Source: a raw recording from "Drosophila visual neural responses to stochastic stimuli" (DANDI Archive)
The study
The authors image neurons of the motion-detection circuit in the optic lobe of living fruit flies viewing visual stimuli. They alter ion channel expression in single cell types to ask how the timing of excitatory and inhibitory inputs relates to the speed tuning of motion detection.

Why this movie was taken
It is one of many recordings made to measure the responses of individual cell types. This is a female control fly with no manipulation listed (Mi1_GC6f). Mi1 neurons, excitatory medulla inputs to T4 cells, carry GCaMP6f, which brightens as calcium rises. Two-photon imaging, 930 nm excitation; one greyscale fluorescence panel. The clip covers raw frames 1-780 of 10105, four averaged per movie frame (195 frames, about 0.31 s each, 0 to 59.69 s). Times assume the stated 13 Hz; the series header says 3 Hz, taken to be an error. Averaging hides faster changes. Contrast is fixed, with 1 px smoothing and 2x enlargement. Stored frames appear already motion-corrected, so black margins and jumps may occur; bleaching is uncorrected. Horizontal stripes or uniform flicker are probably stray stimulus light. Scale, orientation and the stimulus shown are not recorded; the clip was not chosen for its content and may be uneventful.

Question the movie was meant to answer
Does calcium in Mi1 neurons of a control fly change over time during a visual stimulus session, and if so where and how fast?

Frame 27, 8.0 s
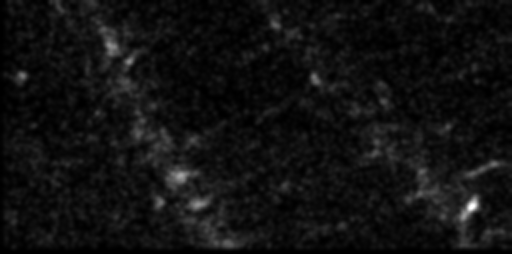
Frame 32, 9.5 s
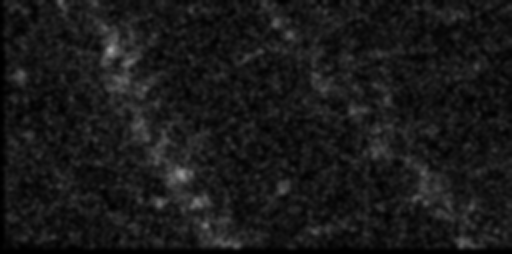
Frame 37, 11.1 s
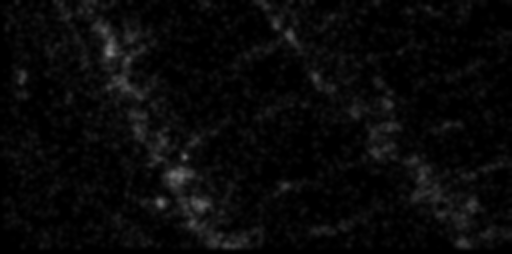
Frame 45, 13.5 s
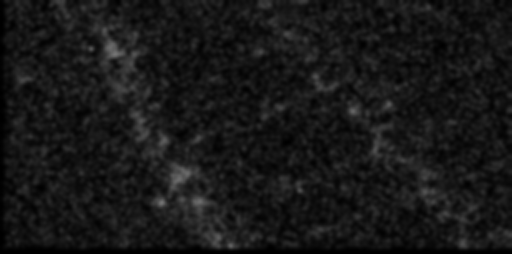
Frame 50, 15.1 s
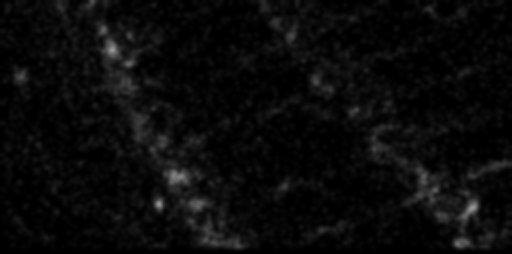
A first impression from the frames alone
A territory in an ON-cell line is active in the dark phase and shuts off at light onset. Seen: before light onsets (for example 8.0, 11.7 and 23.7 s), this clump and its neurite brighten while the other arbors rest. They drop at or shortly after the surge in the remaining columns (8.3 s). The rise starts about 0.3 s to over a second after the faint background falls and builds gradually, whereas the loss is abrupt. It is absent in the dark stretch before 4.0 s, which followed no background drop, and weak after 37 s, when the background stays up. Known: Mi1 is an ON cell, and medulla columnar cells can have antagonistic surrounds. Inference: this is rebound from light-driven surround inhibition in Mi1 columns that the stimulus centre misses, rather than tonic dark activity. An OFF-type cell labelled by the driver, or spatial structure in the stimulus, would also fit. If it is Mi1, T4 would receive input of inverted polarity outside the stimulus.

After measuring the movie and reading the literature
Patch of light-sensing columns fires in the dark
In one fly, while most labelled light-detecting nerve cells flared each time the light came on, a small neighbouring patch brightened in all eight dark periods between flashes, rising about 1.4 seconds after the light went off and falling when it returned, possibly because that patch looks past the edge of the screen.

What cannot be tested comes first: there is no stimulus record, receptive-field map or sparse labelling, and none of the five other movies holds a flash block. The cause is therefore inferred from one fly.

Mi1 neurons are ON cells that excite T4. Here stray light marks a 4 s cycle, half bright and half dark, and most arbors flare at each light onset. A patch at the far end of the second band does the reverse. It stays dim in light and early dark, climbs, and falls when light returns.

The observation is solid. The clump rose in 8 of 8 post-flash dark phases, from 115 to 413 units, with its neurite, a bottom-edge process and a dim neighbouring arbor. Of pixels rising in every cycle, 2211 lie in this corner and 11 elsewhere. Static spots, in-plane shifts and empty tissue beside the clump do not explain it. Averaging four frames blurs timing but cannot create an opposite-phase rise. Corrected half-rise is 1.44 s after light-off in the clump. Clump and neurite are probably one cell; the bottom edge varies independently, so at least two sources are involved. The one dark stretch before the flashes gave +11 rather than +191, but the light before it is unknown.

The best account is Mi1 columns that look past the screen and receive only an inhibitory surround. ON responses fade along the band towards the patch, and three of five patch structures share an ON-like start-up event. Several measurements go against it. The clump and neurite barely share that event. Light does not push the clump below its first-dark level (95 versus 88). A light filter fitted on the flashes predicts ordinary arbors later (r 0.53, 0.31) but not the patch (r 0.13 or less) (all). The clump weakens over cycles while the bottom edge grows. Rebound is thus a hypothesis, and an off-target cell, unseen stimulus structure or state-dependent activity remain possible.

The source paper could not be read; its abstract does not mention this. The kind of effect is known. Lamina ROIs of opposite polarity are attributed to receptive fields outside the screen (PMC8967382). An Mi1/Tm3 study kept only ROIs positively correlated with flashes (PMC6845231), which would discard this patch. C2 inhibition of Mi1 is a candidate circuit (PMC13211874). What is left is the slow time course in one fly. Receptive-field mapping with varied dark duration would decide it.

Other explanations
1. Off-target OFF-type or other cell labelled by the driver (about 16%). For: reversed polarity; clump and neurite, probably one cell, show little start-up transient. Against: at least two independent sources in the same zone, three of five structures with an ON-like start-up event, and a slow 1.4 s delay. Needed: sparse labelling; cannot be run.
2. Spatially structured stimulus, local light or slow darkening during the dark phase (about 15%). For: stimulus not stored. Against: background flat in the dark, slow variable rise. Needed: stimulus record; cannot be run.
3. Spontaneous or state-dependent activity that light gates off (about 10%). For: variable delay, structures with differing amplitudes over cycles, and no prediction from light after the flashes. Against: 8/8 cycles, none in the first dark (1 of 1).
4. Motion, focus or display artefact (about 1%). Against: static spots unchanged, small shifts, empty tissue beside the clump unchanged. Axial motion is not directly measurable. Stored files are single-plane and already registered; 4-frame averaging blurs timing by 0.31 s but cannot make a rise spanning 3 or more bins in opposite phase to its neighbours. The excerpt starts at raw frame 1, so the light before the first dark is unknown, which weakens the 'needs prior light' reading.
Percentages are judgements.

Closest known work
Nearest: PMC8967382 (passages opened), lamina neurons: a minority of ROIs respond with opposite polarity, stated to have receptive fields outside the screen (citing Fisher 2015 and Freifeld 2013, not opened). Same: reversed polarity to screen light. Differs: cell type; no delayed ramp in the passages read.
PMC6845231 (passages opened): Mi1 and Tm3 calcium to full-field flashes; only ROIs positively correlated with the stimulus kept. Same cell type and paradigm; the excluded ROIs are not described in the passages read.
PMC13211874 (passages opened): Mi1 returns to baseline at light-off; C2 is GABAergic, multicolumnar, ON and shapes Mi1. Differs: no off-screen Mi1 or dark ramp in the passages read.
PMC8371135 (passages opened): contrast-opponent fields in OFF-pathway cells; different cells.
PMC6823504 (passages opened): Mi1 voltage under full-field noise on a panoramic screen; no reversal in the passages read.
Left as new: only the time course, a rise half complete about 1.4 s into the dark and absent in the one dark stretch before the flashes, in one fly.

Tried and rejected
Background leak as cause: rejected, background flat while the clump rises. In-plane movement: rejected. Optical bleed from the clump: rejected for the adjacent arbor, empty tissue flat, gap only +13. A single stray cell for the whole patch: disfavoured, clump and bottom edge independent (r -0.24), but clump plus neurite may be one cell.
Lag correlation after 37 s: uninformative, ON arbors give the same sign. Flash-trained filter on the later epoch: works on ON arbors, fails on the patch, counted against the reading. Reversed patches in other movies: no flash blocks. First motion script failed on a library argument, rerun in a check. Raw 13 Hz data not available.

